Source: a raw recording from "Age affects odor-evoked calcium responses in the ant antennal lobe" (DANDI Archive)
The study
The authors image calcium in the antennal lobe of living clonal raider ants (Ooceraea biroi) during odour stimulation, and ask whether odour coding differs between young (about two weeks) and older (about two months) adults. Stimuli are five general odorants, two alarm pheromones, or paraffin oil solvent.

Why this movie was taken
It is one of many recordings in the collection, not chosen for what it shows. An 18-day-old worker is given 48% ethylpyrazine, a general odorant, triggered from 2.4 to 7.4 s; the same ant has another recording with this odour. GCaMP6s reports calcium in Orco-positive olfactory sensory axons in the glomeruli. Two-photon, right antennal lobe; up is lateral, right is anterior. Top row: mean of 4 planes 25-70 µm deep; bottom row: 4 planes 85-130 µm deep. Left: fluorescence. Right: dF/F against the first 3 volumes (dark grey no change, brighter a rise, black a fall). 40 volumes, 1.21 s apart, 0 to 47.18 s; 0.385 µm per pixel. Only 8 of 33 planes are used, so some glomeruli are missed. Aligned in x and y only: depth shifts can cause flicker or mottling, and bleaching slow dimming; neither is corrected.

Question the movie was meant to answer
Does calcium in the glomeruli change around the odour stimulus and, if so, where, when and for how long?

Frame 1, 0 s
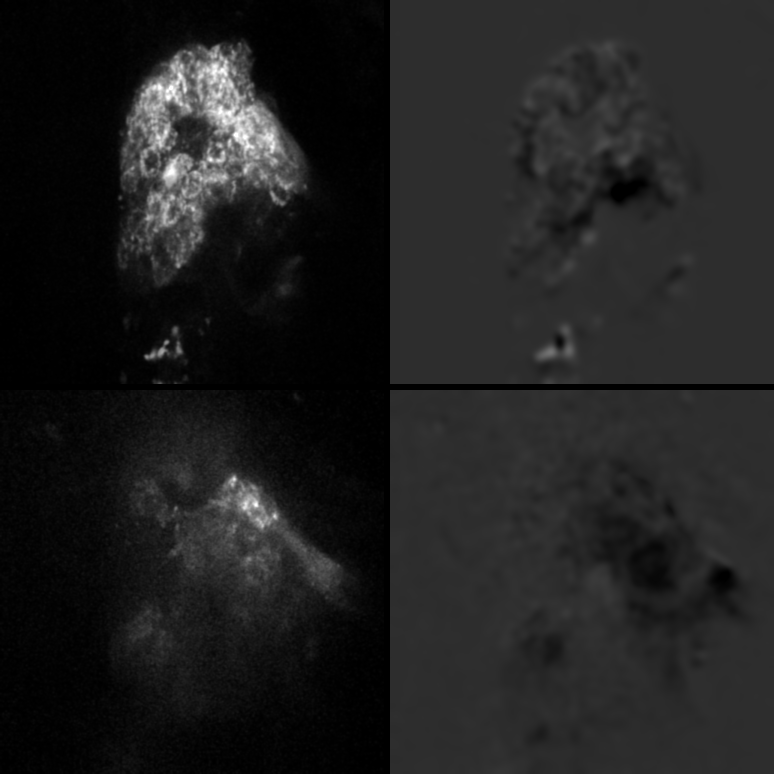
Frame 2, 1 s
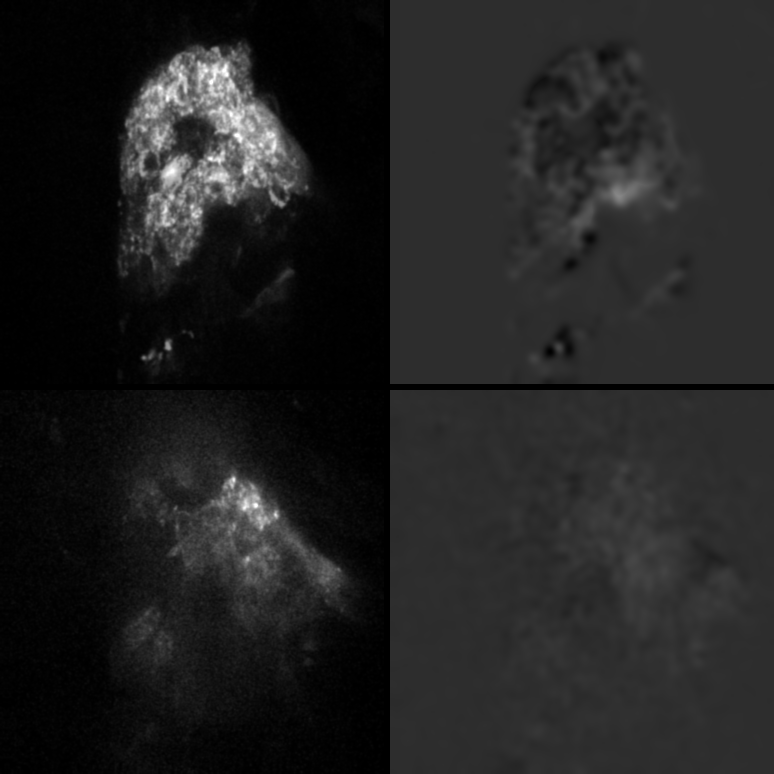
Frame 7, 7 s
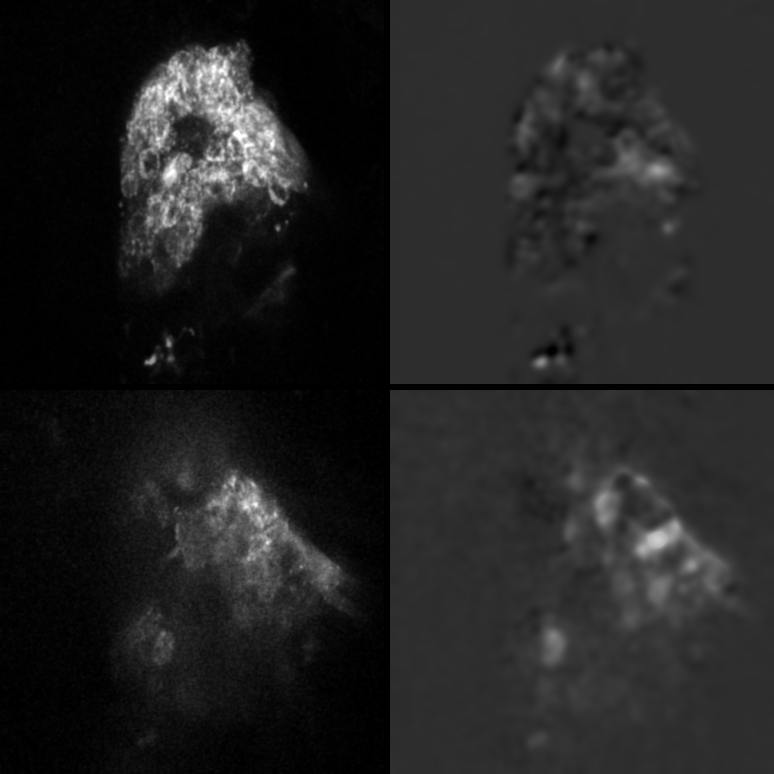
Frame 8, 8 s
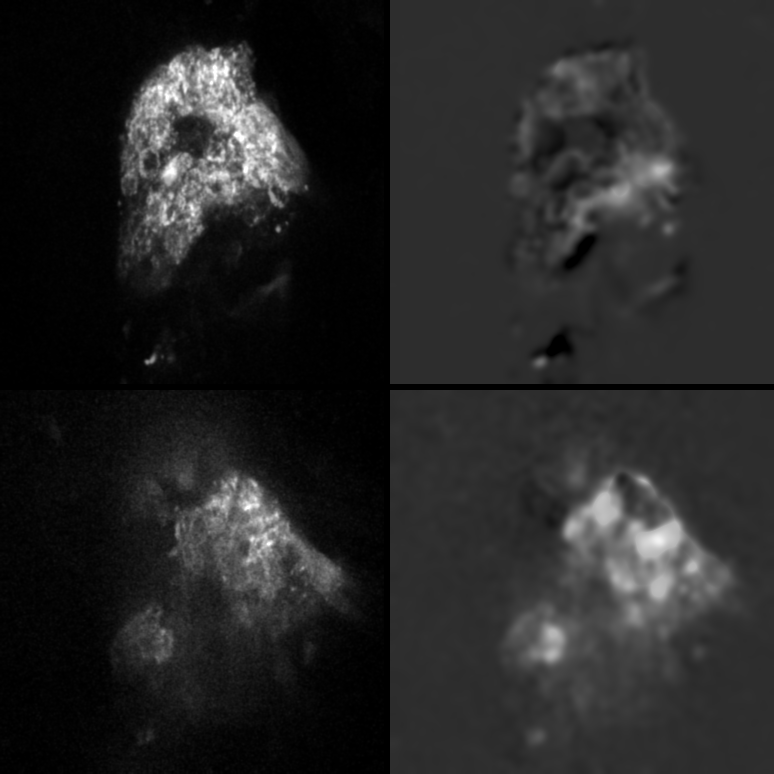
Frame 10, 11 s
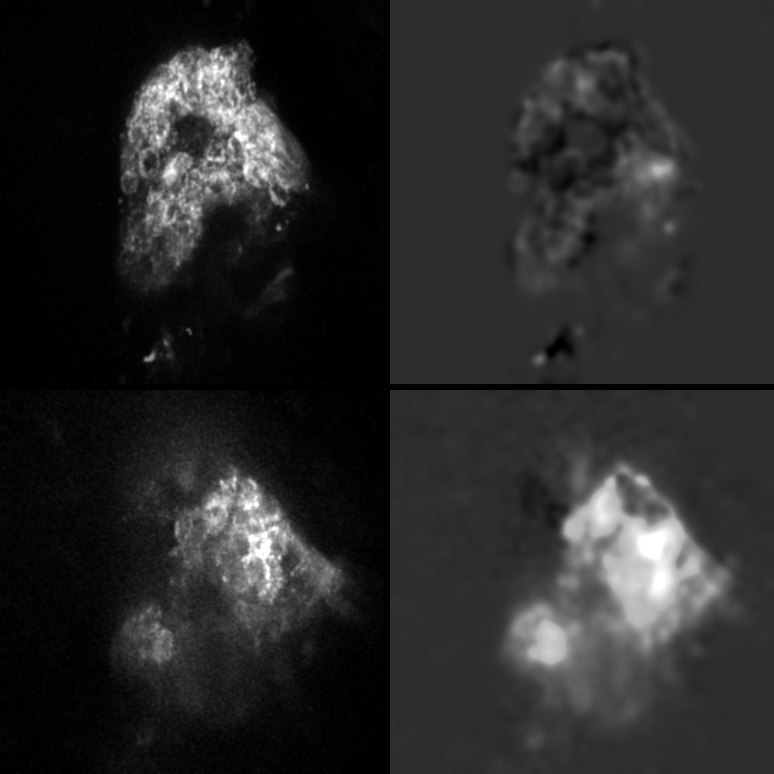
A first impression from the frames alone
The movement that dims the deep lobe looks nearly rhythmic, about every 4-5 volumes. The tract's end is low at about 0, 6, 12, 17, 22, 28, 33, 38 and 44 s (frames 1, 6, 11, 15, 19, 24, 28, 32, 37), so spacing is 4-5 volumes, roughly 5-6 s. It starts before odour and continues through it. The notes treat each dip as an isolated shift, but the near-regular spacing suggests a physiological rhythm. Haemolymph pumping, an antennal circulatory organ, gut or muscle contraction are guesses. Extra lows at 25, 36 and 47 s, themselves about 11 s apart, suggest a faster rhythm aliased by 1.21 s sampling, or two rhythms. If predictable, it could be regressed out to reveal the true odour time course.

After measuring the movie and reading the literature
Brain jolts dim deep lobe; rhythm not established
The deep part of this ant's smell centre dimmed sharply 11 times in 40 scans, most likely because tissue moved, but only 5 of the 10 gaps between dips fit the proposed 5-6 second rhythm, and two other trials from the same ant do not show it.

The proposed rhythm could not be given its decisive test: depth in each volume cannot be measured from two averaged slabs, and no body video exists here. The tests that could be run do not establish it.

The dimming itself is real. In 11 of 40 volumes the end of the labelled tract falls more than 10% below its local mean. Five dips measured singly lose 15-30% and recover within one volume. The medial edge of the main deep group follows closely and the medial-posterior cluster less so.

Movement is the likeliest cause, but this is inference. In 11 of 11 dips the deep glomeruli shift one way, and in 10 of 11 the tract shifts the other way. These displacements are only 0.1-0.2 um, the medial group dims without shifting, and small alignment errors cannot be ruled out. A change in fine pattern that first looked like a depth shift mostly disappears when simple dimming and noise are allowed for: only 2 of 11 dips stand out. Real displacement and a shadow from tissue moving above therefore both remain. Calcium events are unlikely, because the upper lobe does not follow and both fall and rebound are fast for GCaMP6s. The upper planes have their own jumps, largest in the medial structures at frames 4, 13, 14, 19 and 32, which only partly coincide with deep dips. A single cycle to be regressed out is not supported.

The spacing is 5, 5, 8, 1, 2, 2, 4, 4, 5 and 3 volumes: 5 of 10 intervals fit the claim. Frame 15 is not a dip, and frame 20, as low as 19, was absent from the stills. A test built for a 4-5-volume train favours it at the tip (p about 0.015), but correcting for choice of spacing gives 0.09, and 0.11-0.21 in related regions. The ordinary spectrum shows nothing significant over all periods, but would miss most jittered trains. Neither of two other movies from this ant, nor any of three from other ants, shows the train. A weak rhythm in this one trial, or an undersampled faster pump, is not excluded.

The nearest paper opened reports translations of several micrometres in fly brain imaging. A fly paper on muscle-driven brain pulsations is closer in topic but could not be opened. The source authors stabilised planes and excluded some trials for motion. For this recording, one-volume dips in the averaged deep planes should not be read as odour dynamics; that is the only practical lesson, and it is ordinary.

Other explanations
1. Quasi-periodic physiological movement at 5-6 s. FOR: train test p=0.012-0.015 uncorrected; last five dips (24, 28, 32, 37, 40) CV 0.18, a subset chosen after looking. AGAINST: corrected p=0.09-0.21; frames 15 and 19-22 break the train; 0 of 5 other movies. About 10%.

2. Faster pumping, undersampled at 1.21 s. FOR: dips complete within one volume; insect pumps of suitable rate exist. AGAINST: a stable aliased rhythm should give a spectral line; none found. A jittery one is untestable here. About 13%, as contributor.
(1 and 2 are possible causes of the movement, not alternatives to it.)

3. Shadowing by tissue moving above. FOR: dimming strongest medial-anterior, upper lobe spared; pattern change mostly no more than dimming predicts. AGAINST: consistent opposite y shifts; visible medial structures do not move with dips. About 20%; may combine with displacement.

4. Synchronous calcium events in sensory axons. FOR: reported in late ant pupae (PMC13733831, abstract only); odour is present in this movie. AGAINST: upper lobe does not follow; one-volume fall and rebound is fast for GCaMP6s (established knowledge); y shifts. About 5%.

5. Registration or other technical fault. Dimming could bias alignment and produce sub-pixel shifts; not excluded for the shifts, but alignment does not remove 15-30% of light from a region. Laser or detector fault is disfavoured because the upper planes and lateral deep haze do not dim. About 5%.

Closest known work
Nearest opened: PMC5654786 (passages read) reports 'frequent translations of several micrometres' when imaging the Drosophila brain. Same: brain movement spoiling two-photon signal in an insect. Differs: fly; no rhythm in the passages. Left as new: only that such dips also occur in this ant recording, a routine artefact; no rhythm is established.
Nearest by topic, NOT opened: Kay, Eberl & Wang 2021, J Exp Biol (10.1242/jeb.242699; unavailable), known from its title in a reference list: a muscle drives haemolymph flow through Drosophila antennae and generates brain pulsations. Rate not checked.
PMC11525290 (passages read): cockroach antennal heart 27.3 +/- 9.8 beats/min; candidate pump, no brain movement.
PMC2944847 (passages read): mosquito abdominal contractions, 52.8/min in bursts of 5.37, about one burst per 6 s (my arithmetic); different insect and body part.
PMC12214772 (passages read): movement of brain and intervening tissue alters two-photon signal; fly larvae.
PMC7318612 (search opening only): z-motion correction in mice.
PMC13733831 (abstract only): synchronous calcium events in late ant pupae; not movement, not adult.
PMC2841603 (opened, no match on movement terms): ant antennal lobe imaging.

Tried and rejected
- Pattern change as proof of depth shift: rejected after a dimming-plus-noise control (2 of 11 medial-group dips). That control borrows residuals that include real motion, so it is conservative; lateral shifts of 0.5-1 px or mild blur hardly change correlation (0.987-0.999), so it is also insensitive to small movements.
- Spectra with two detrending widths: no peak beyond shuffled data over all periods; one of eight band tests reached p=0.046. Underpowered for jittered trains (31%), so replaced by the matched test.
- Longest chain of local minima 4-5 volumes apart: nine found; shuffled data give nine or more in 6%.
- Predicting deep dips from upper planes: failed (an earlier run crashed).
- Period by thirds: about 6.2, 14.4, 5.2 s, not stable.
- Common clock across movies: |r| at most 0.23.
- Depth from 33 planes: impossible with this export.
- Projection check: each bottom panel averages 4 planes taken 15 um apart, aligned only in x and y. Depth motion can therefore appear as dimming, and alignment may leave sub-pixel shifts. The dF/F baseline includes frame 1, itself a dip, so rhythm tests used the fluorescence panel. The stills omitted frames, including dip frames 20.

